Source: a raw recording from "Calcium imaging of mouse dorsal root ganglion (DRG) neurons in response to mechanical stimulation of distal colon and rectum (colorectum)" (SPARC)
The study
The authors keep the mouse colorectum attached to its spinal nerves and DRGs ex vivo in warm Krebs solution, stimulate the colorectum mechanically (distension, mucosal shear) and chemically, and image whole ganglia to find which neurons respond and where they lie.

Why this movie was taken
It is one of many recordings made to survey colorectal sensory neurons ganglion by ganglion. It shows the L6 DRG of mouse 20200924 (saline group). VGLUT2 sensory neurons express the calcium sensor GCaMP6f (brighter when calcium rises); only a small share of a ganglion's neurons serve the colon. The stimulus, read from the file name, is graded distension (steps from 15 to 60 mmHg); onset times are not recorded. Left: widefield fluorescence, reduced in size. Right: the same field, aligned, showing each spot's rise over its baseline relative to its surroundings (black none, white 7%), lightly smoothed. The right panel hides changes shared by the whole field; movement, focus shifts or debris can light it up, and rings or crescents there are probably dust. One frame in 7 was kept (175 of 1225), so brief events may be missed. No time stamps; complete recordings in this series last about 30 to 35 s. Scale not recorded.

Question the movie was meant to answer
Do any neurons in this ganglion change their calcium signal during colorectal distension, and if so which, when and for how long?

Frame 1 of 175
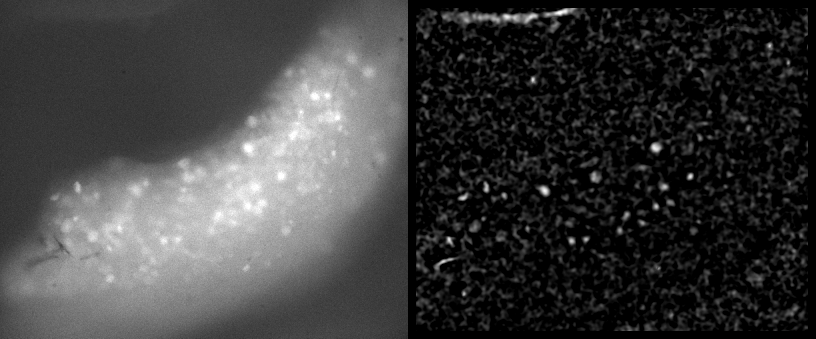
The L6 dorsal root ganglion holds the cell bodies of sensory neurons, each with one axon branch reaching the periphery and one entering the spinal cord. Those few that serve the colorectum have endings in the gut wall. When distension stretches that wall, mechanically gated channels depolarize the endings and, if threshold is reached, spikes travel along the nerve. Spikes that invade the soma open voltage-gated calcium channels, and GCaMP6f brightens within a fraction of a second, then fades as calcium is cleared. The pressure steps should show which neurons respond and, roughly, at what load, although the soma signal reports firing only indirectly.

Scattered VGLUT2-lineage somata are visible along the curved ganglion against a hazy glow from out-of-focus cells and tissue. Their raw brightness mixes sensor expression, depth and resting calcium, so a bright soma is not necessarily an active one. About a dozen compact, soma-sized spots already sit above their own baseline. Some may be neurons firing spontaneously or recovering from earlier activity, but bleaching or slight tissue drift could also raise them at the start. The arc beside the dark fibres at one end is probably debris moving. No distension response can be assigned yet; later frames must show whether these spots decay or rise again.

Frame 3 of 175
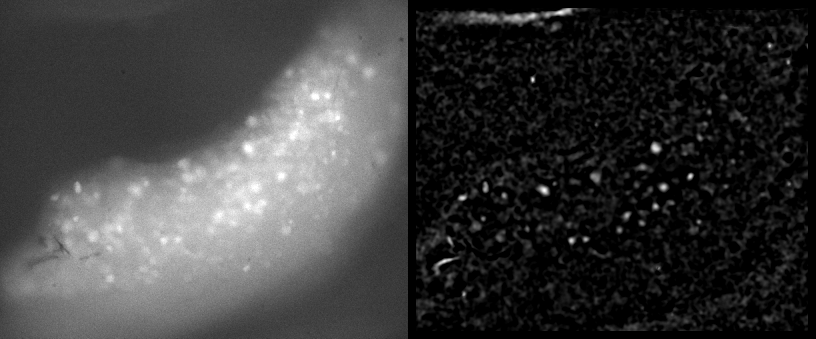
No additional neuron clearly joins the active set over what is probably about 0.4 s. The same dozen or so soma-sized spots stay above their baselines in the same places, with no obvious rise or decay. One mid-ganglion soma, below the brightest spot, and a few fainter neighbours stand out slightly more, but the background grain also falls after the first frame, so this need not be calcium entry.

A just-fired burst could look this steady, because calcium clearance from a large DRG soma, together with GCaMP6f decay, can outlast this interval. Still, many scattered cells holding a similar offset with no visible onset fits slow bleaching or a small tissue shift better than synchronous recruitment by gut stretch. A compact spot outside the ganglion, where no neuron is visible, is equally persistent, showing that a nonneuronal source can mimic a soma signal here. There is still no identifiable distension response.

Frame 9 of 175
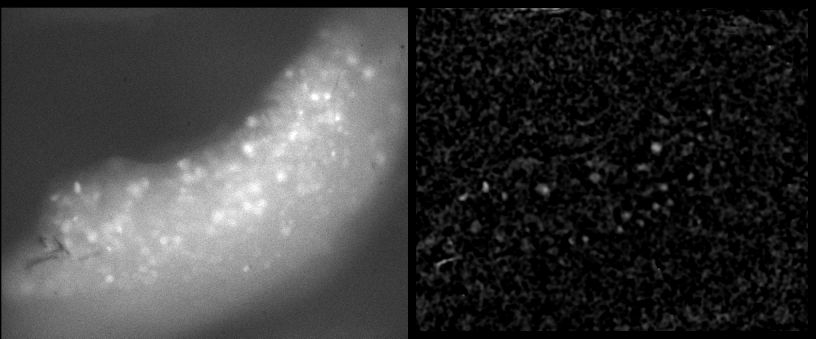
The ganglion probably moved here, rather than a set of neurons ending a burst together. The dozen raised somata hold almost steady for most of roughly a second, then nearly all dim together over the last two frames, about 0.4 s. GCaMP6f can fall that fast, but independently firing neurons would not be expected to stop in unison. The spot outside the ganglion, where no neuron is visible, vanishes at the same moment, and the alignment has to shift the field just then. The somata also look slightly softer, so some focus change is likely.

This favours the tissue-shift reading of the early offsets over slow bleaching, and weakens spontaneous firing or recovery from it. A small elongated spot near the end with the dark fibres fades least, but with no fresh rise it cannot be called active. Distension might tug the ganglion through its attached nerve, though that is a guess. No neuron shows a calcium onset.

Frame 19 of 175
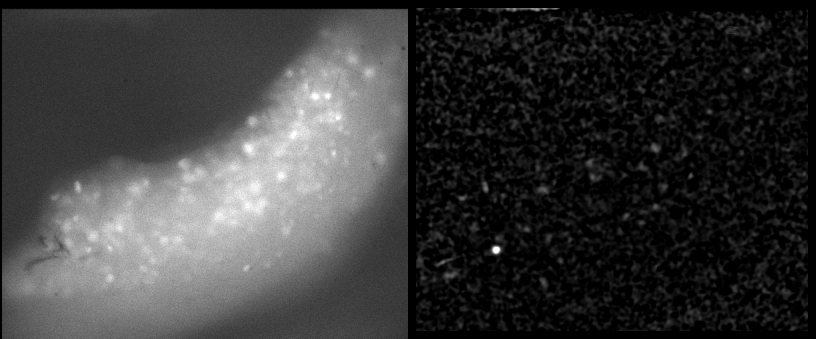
One neuron near the ganglion end with the dark fibres probably begins firing, the first convincing calcium onset in the recording. Its compact soma leaves baseline within about 0.4 s of the ganglion's shift, reaches the display limit roughly half a second later and stays there. The raw soma also brightens by about a tenth against its surroundings, so debris uncovering a spot is unlikely. A spike train loading calcium faster than it is cleared fits, although the clipped display hides the true peak.

The ganglion meanwhile stays in its new position instead of springing back, as it might if the gut were being held stretched and pulling on the nerve. That makes a colonic afferent answering an early, low-pressure step plausible, but the pull is inferred and spontaneous firing remains possible.

Near the outer margin, a second soma starts a faint rise over the last 0.6 s or so, too weak to call yet. The other offsets keep fading slowly, so bleaching or drift may add to the shift.

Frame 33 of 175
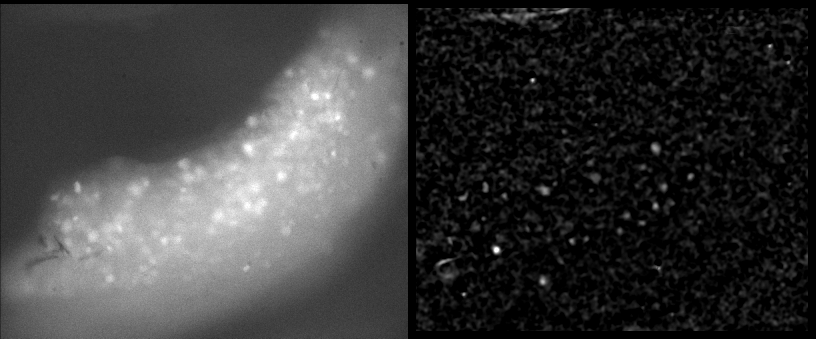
The first neuron probably keeps firing through a held stretch of the gut. Its soma stays strongly above baseline for roughly another 2.5 s, with a slight decline late on that may mean adaptation has begun. Throughout that time the ganglion holds its displaced position. At the end it moves part of the way back, about 5 s after it first shifted. Distension steps of 5 s are used in published work with this preparation [PMC6513768], so the shift and return may mark the first pressure step, although no pressure record confirms it.

The second neuron, near the outer margin, is now a candidate responder. Its faint rise strengthens, sinks for about half a second, then climbs again to a higher level while the rest of the field is quiet. That could be irregular firing whose calcium is only partly cleared between bursts.

The many somata that reappear in the last two frames were probably not recruited. They return with the ganglion's movement, together with the non-neuronal spot outside it and a sharper debris arc. This strengthens movement over bleaching as the cause of those offsets.

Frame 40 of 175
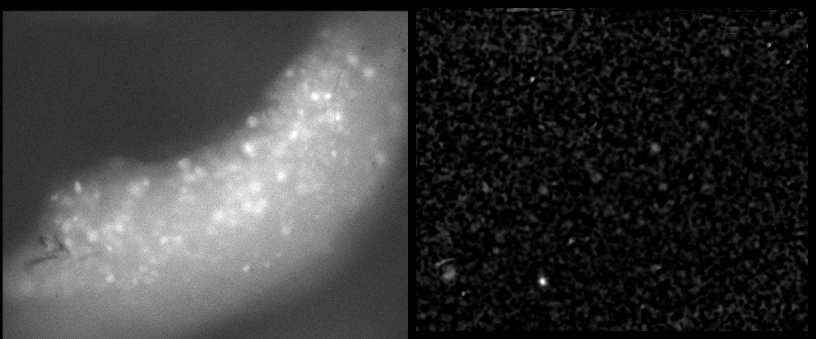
The first neuron has probably slowed or stopped firing as the stretch on the gut eased. Its soma begins to fall just after the ganglion moves back and drops over roughly 1.3 s to about a quarter of its earlier displayed rise. The movement-linked offsets elsewhere hold during most of this, so tissue shift is unlikely to explain the fall. GCaMP6f signals of this kind fade that way once spikes become sparse, which favours continued firing for the earlier plateau of about 5 s. A pressure drop is now a good explanation for the timing, with adaptation or the end of a spontaneous burst as alternatives.

The second neuron, near the outer margin, is now a convincing responder, and it does not follow the first. Its soma keeps climbing while the first fades and stays strong as the ganglion shifts again in the current frame and the other offsets dim together, the opposite of what shared movement would do. If the gut did relax, its firing outlasted the stretch. A dim soma-sized disc beside the debris also persists, but moving debris could produce it.

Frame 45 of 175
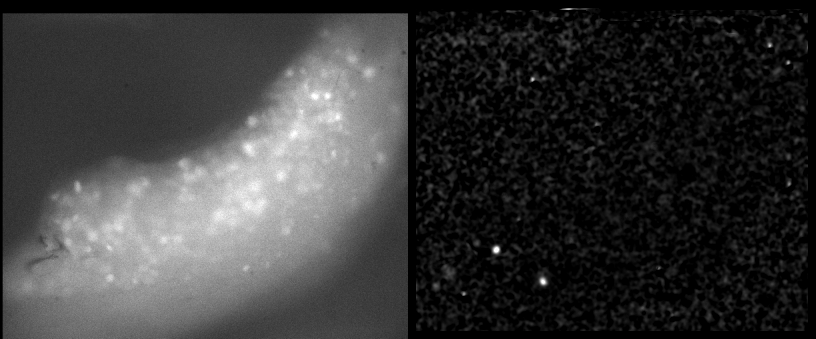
The first neuron resumes firing almost as soon as the ganglion is displaced again. Its soma, still carrying a trace of calcium, climbs to near the display limit within about 0.6 s of the shift, then holds. It stays bright after the ganglion has settled, while the scattered offsets sink into the background, so fresh calcium entry explains it better than movement.

This repeats the first episode, in which the same soma rose within about half a second of a shift, and the ganglion now sits farther from its starting position than it did then. A second, stronger pressure step pulling on the nerve and stretching the neuron's endings would explain both the movement and the firing. A gut contraction or intermittent spontaneous firing could do so less economically. The quick restart shows that the earlier fall was not lasting adaptation.

The second neuron stays strongly raised, so the two now overlap, as a shared stimulus could produce, although their separate onsets suggest different thresholds or firing patterns. The disc beside the debris fades with the other offsets, weakening its case as a responder.

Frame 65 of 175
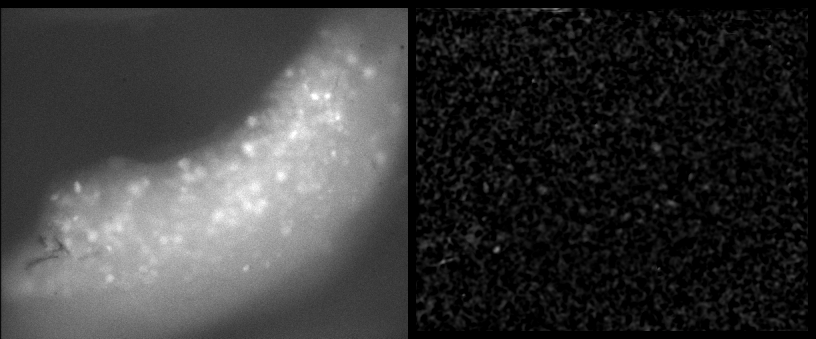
Both responding neurons slow down while the ganglion is still held in its displaced position, which looks like adaptation to a maintained stretch. The first neuron, nearer the dark fibres, falls from near the display limit over about 1.5 s, then rebounds twice before sinking, as short bursts would produce. Passive clearance alone should keep falling. The second, near the outer margin, stays strong for about 2 s, drops to roughly a third of its peak within a second, holds a weak signal for most of another second and reaches baseline at the end.

These declines occur while the field is steady, so movement is an unlikely cause. Only then does the ganglion move back, again about 5 s after it was displaced. The matching duration strengthens the idea that such holds are pressure steps, though spontaneous bursts ending by chance remain possible.

The first neuron's last drop is less certain, because the return of the ganglion also changes focus and the non-neuronal spot fades with it. The faint mid-ganglion discs appearing then are not convincing recruits. The patches beside the debris are diffuse and probably movement.

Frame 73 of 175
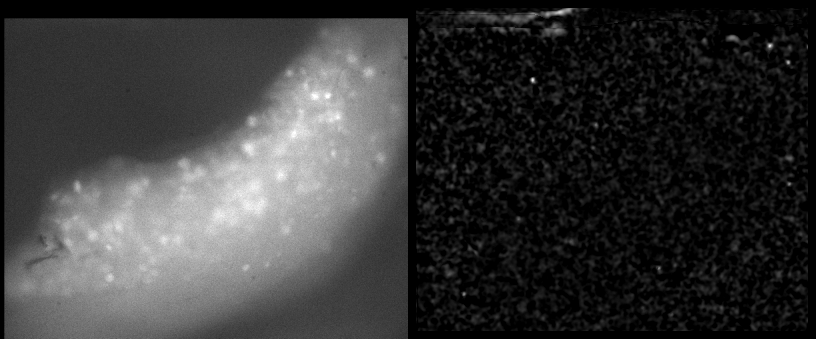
Both responding neurons go quiet while the ganglion rests near its starting position. The first neuron, nearer the dark fibres, loses its remaining trace gradually over about 1.5 s, reaching baseline only at the end, while the second shows no new rise. The first soma keeps falling while offsets elsewhere strengthen, so its decline was probably real calcium clearance. Relaxation of the gut between pressure steps would explain the shared silence; ended bursts or adaptation are alternatives.

About a dozen somata brighten together for roughly 1.5 s, as long as the ganglion stays near its starting position, then fade together as the tissue makes its largest shift so far and its cells blur slightly. The sharp points growing outside and at the edges of the ganglion match fixed dark specks, so they are dust uncovered by alignment. Because the soma offsets vanish while dust persists, focus change probably drives them more than sideways shift. The new displacement is the third and exceeds the two before, as a rising series of distensions might produce, but no neuron has yet been recruited with it.

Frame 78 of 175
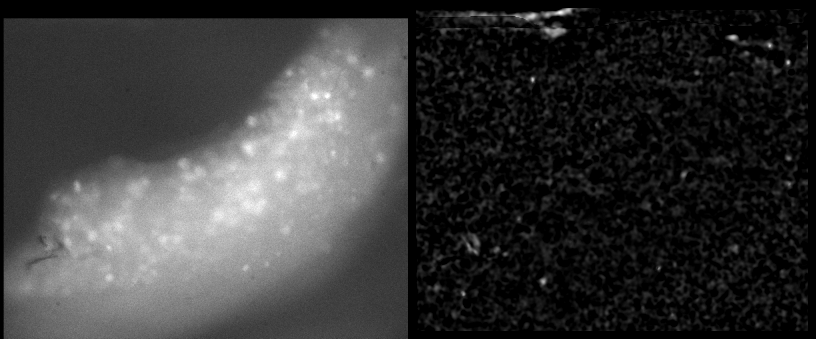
The second neuron fires again almost as soon as the ganglion is displaced. A compact spot in its position near the outer margin leaves baseline within about 0.2 to 0.4 s of the shift and strengthens over the next 0.8 s. The dust signals hold or weaken and most somata stay dark, so a general shift does not easily explain it. The first neuron may be restarting too: two small spots emerge beside the dark fibres late on, one in its position, but they are weak and close to a streak of moving debris.

Mid-ganglion, toward the end away from the dark fibres, a faint patch begins to brighten on one flank of a bright soma at the same time. The bright soma itself dims with the other offsets, so the patch does not follow them and may be a neighbouring cell gaining calcium, though the rise is still small.

Three somata starting within about a second of the largest displacement so far makes a new pressure step a more plausible common drive, with a gut contraction as the alternative.

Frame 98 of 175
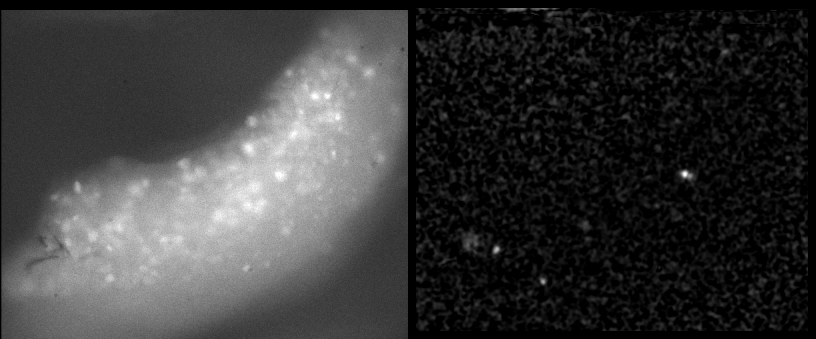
A third neuron, mid-ganglion toward the end away from the dark fibres, joins the active set. The patch on the flank of the bright soma climbs almost continuously for about 4 s, the whole time the ganglion is held displaced, and ends as a compact, strongly raised spot. The bright soma beside it stays dark on the change map until the ganglion moves back, so two overlapping cells, one gaining calcium, explain the picture better than dust. Such a slow climb suggests calcium accumulating during sustained low-rate firing.

The first neuron has restarted: its spot beside the debris rises and falls several times and survives the ganglion's return, while the debris streak blurs. The second neuron does the same, sinking to about half within a second and then peaking repeatedly, as intermittent bursts would.

All three overlap during a hold that again lasts about 5 s before the ganglion swings back, making a common gut stimulus more plausible. The third neuron's entry only at this larger displacement could reflect a higher pressure threshold, but spontaneous firing remains possible.

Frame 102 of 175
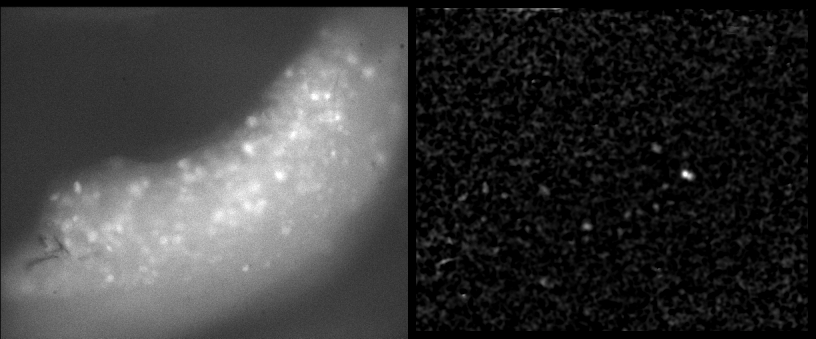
The first and second neurons slow their firing together once the ganglion has moved back. The first, beside the debris, falls by more than half over this roughly 0.8 s; the second, near the outer margin, holds longer, then weakens, leaving a trace. The first neuron also faded after each earlier return, so the shared decline fits a drive that eases when gut pressure drops.

A focus change is still an alternative, because several scattered somata and the debris arc return as the two fade, and cells at different depths can sharpen and blur in opposite directions. However, the calcium keeps falling after the ganglion has almost settled.

The third neuron stays strongly raised. Its spot now looks two-lobed because the bright soma beside it has come back with the other movement-linked offsets; the active lobe itself has not moved. Firing that outlasts the stretch, or calcium cleared slowly, would both keep it up. Another mid-ganglion soma brightens, but with the returning offsets, so it is not yet a recruit.

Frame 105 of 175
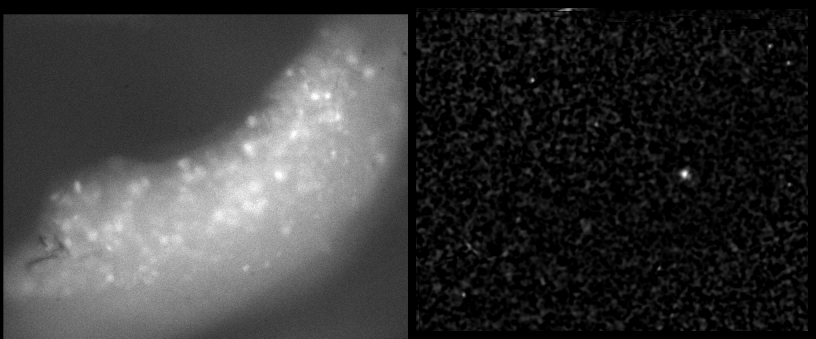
The third neuron, mid-ganglion, probably still holds raised calcium and is now the strongest active cell. Its soma stays high for about another 0.6 s while the tissue begins another large shift and the scattered offsets fade together. The second lobe beside it disappears with those offsets, while the active lobe stays at full strength in the same place. This supports two adjacent cells, an active neuron and a bright but unresponsive neighbour, over one bright soma being displaced.

The other mid-ganglion soma I was watching sinks with the rest, so no recruitment can be claimed for it. The first neuron loses its remaining signal over this interval, and the second, near the outer margin, keeps only a faint trace. Both were visible earlier when the offsets were low, which makes a real pause in firing more likely than focus alone. The third neuron's persistence through the pause suggests different adaptation or slower calcium clearance, or firing unrelated to the stretch.

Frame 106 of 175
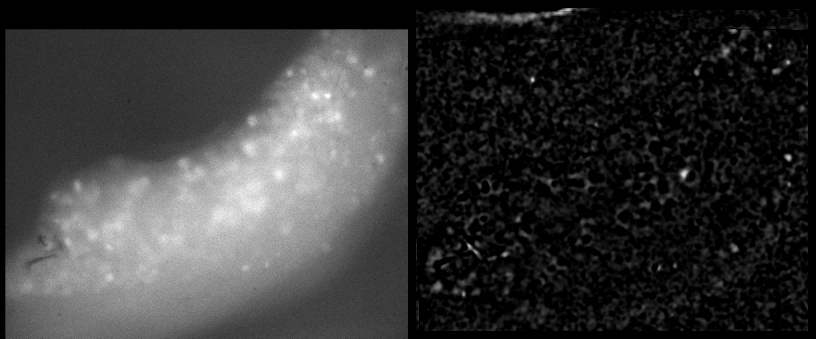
The ganglion is displaced abruptly in about 0.2 s, the fourth and largest shift of the recording, leaving it about three soma diameters from its starting position. Each earlier shift was larger than the one before and was held for about 5 s. Two other recordings of this ganglion under the same stimulus also show four growing shifts, and published distensions in this preparation use four 5 s steps of 15, 30, 45 and 60 mmHg [PMC6513768]. The likeliest cause is therefore the gut pulling on the attached nerve at each pressure step, here probably the top one; handling or bath flow would not be expected to follow such a staircase.

No neuron is convincingly recruited in this instant. Mid-ganglion somata blur into dark centres with faint rims, while cells near both ends and the outer margin brighten, so the curved ganglion probably tilted through the focal plane.

The third neuron's spot persists in place on the flank of its blurred neighbour, now a dark hole, so its smaller look cannot be read as slower firing. The small spots near the dark fibres return together with the debris edges, so they do not show the first neuron restarting.

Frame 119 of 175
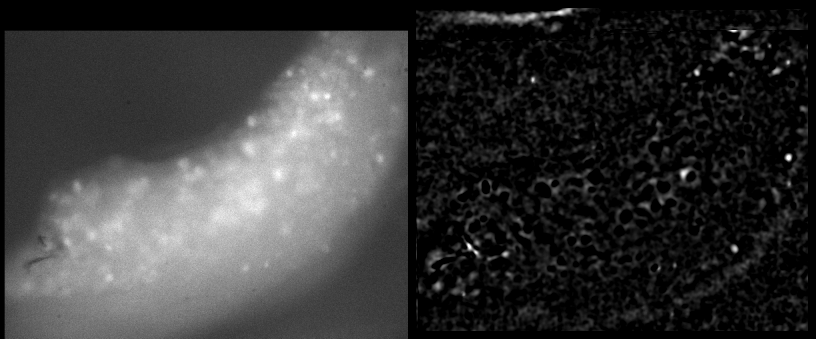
The second neuron, near the outer margin, answers the largest displacement with a short burst. Its soma starts to rise within about 0.4 s of the shift, peaks some 0.4 s later and has faded by roughly 2 s after the shift, all while the ganglion sits steadily in its new position. The brevity, if this is the highest pressure, could mean fast adaptation or muscle accommodating to the stretch.

The third neuron, mid-ganglion, still holds raised calcium. Its spot keeps its place and strength on one flank of a bright soma whose own image is blurred into a dark hole, and it had risen before this tilt. A shift of that soma alone would not have produced it then.

The first neuron cannot be judged: the tissue around it has gone out of focus and debris edges lie beside it, so silence and a hidden response look alike. Two compact spots farther along the outer margin appeared with the jump and stay almost constant, so sharper focus is likelier than recruitment.

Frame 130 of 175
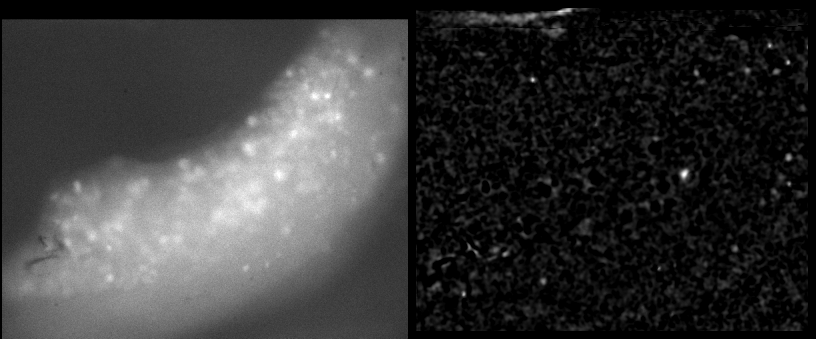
The second neuron, near the outer margin, fires again while the ganglion is still held in its displaced position. Its soma leaves baseline about 1.4 s before the ganglion moves, rises, dips, and peaks once more just before the return, so movement did not create it. Together with its earlier burst, this looks like intermittent firing during a held stretch.

The third neuron, mid-ganglion, keeps raised calcium throughout. When the tissue swings back over about 0.4 s, some 5 s after it was displaced, the dark centres and pale rims around other somata largely fade, and the third neuron's spot loses its dark hole yet stays bright and compact. An artefact of displacement should have shrunk with the hole. Continued firing or slow clearance explains the signal better.

The two compact spots along the outer margin dim sharply with the same movement, so focus probably lit them. A faint spot appears beside the dark fibres in the current frame, in the first neuron's position, too weak to call. The return probably marks release of gut pressure, which would let the nerve slacken.

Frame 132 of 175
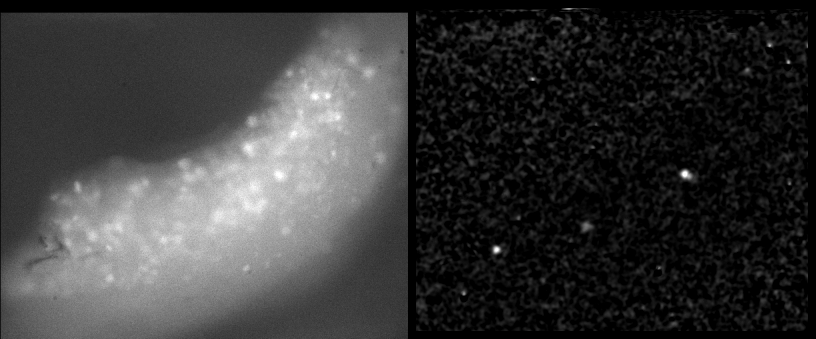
The first neuron, beside the dark fibres, is seen with high calcium again as the ganglion finishes moving back. Its compact spot is faint at the start, strong 0.2 s later and stronger still after another 0.2 s. Meanwhile the debris edges around it vanish and most other somata stay at baseline, so calcium explains it better than debris or shared movement. Its onset could be earlier than it looks, because the shifted focus may have hidden a soma that was already active during the stretch. A burst triggered by release of the stretch is the alternative.

The third neuron stays strongly raised, and its spot is rounder now that the dark centres and rims elsewhere have gone, which further supports real calcium. The second neuron, near the outer margin, fades by about half, as clearance after the burst it fired during the hold would produce. All three therefore overlap briefly, as a shared gut stimulus could cause, though no pressure record tests this.

A faint mid-ganglion disc becomes slightly clearer, but could be refocusing.

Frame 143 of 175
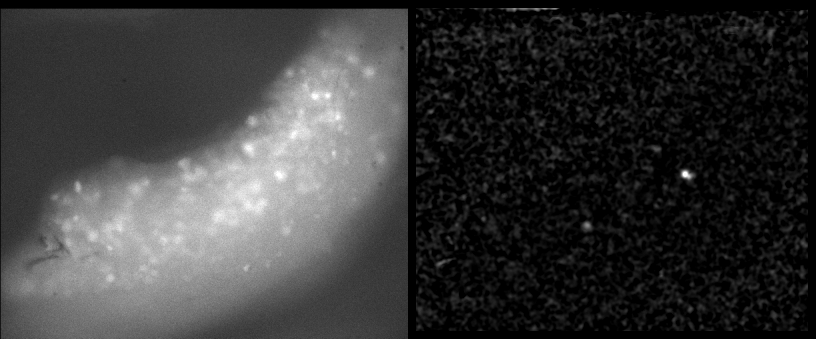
The first and second neurons each finish a last bout of firing, while the third neuron, mid-ganglion, keeps its calcium high. The first soma, beside the dark fibres, falls steadily from its peak, halving in about 0.8 s and reaching background by the end, a course that suits GCaMP6f once spikes cease. Dust points fade over the same period, so slight drift may contribute, but the third neuron holds steady through it.

The second neuron, near the outer margin, fires once more as the first fades: its soma rises within about 0.6 s, then declines over the next second. The ganglion has moved most of the way back by then, so this burst follows the stretch instead of accompanying it. Residual tone in the gut wall, or spontaneous firing, could drive it.

The third neuron has now been raised for probably about 13 s, far longer than these bouts, and through one displacement and two returns. Prolonged firing or very slow calcium handling could explain that; a position offset fits poorly. The faint mid-ganglion disc persists after the field settles and stays slightly stronger than before, so it could be a weak fourth responder without a clear onset.

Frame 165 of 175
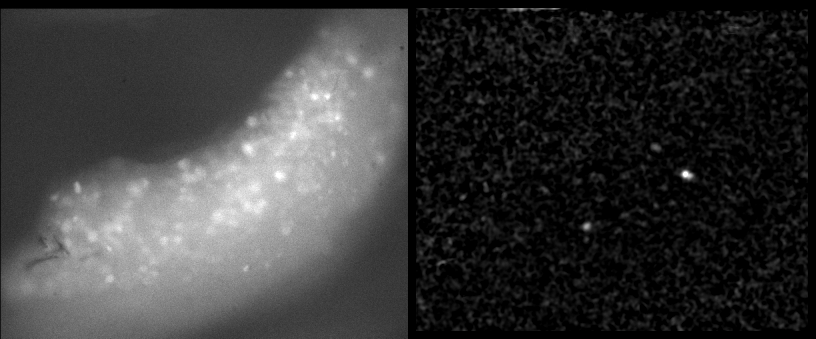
The first and second neurons stay at baseline for most of roughly 4 s while the ganglion rests undisturbed near its starting position. With no displacement there is probably no strong stretch, and both fall silent, as they did together during the pause after the second hold. Movement is unlikely to be hiding large responses. The first soma, beside the dark fibres, shows a faint rise in about the last half second, too weak to call a burst.

The third neuron, mid-ganglion, stays strongly raised, now for probably about 18 s. Its level hardly changes, although the clipped display would hide slow modulation. Steady position and the earlier gradual climb argue against an offset, so prolonged firing or slow calcium clearance is likelier; in a damaged cell, calcium could also stay high without firing.

The faint mid-ganglion disc continues to strengthen slightly without a clear onset. Other somata that appear when the ganglion returns have weakened over the recording, so a shared offset explains the disc poorly, but weak firing and slow local drift cannot be separated. A weaker spot over another bright soma flickers and is not a recruit.

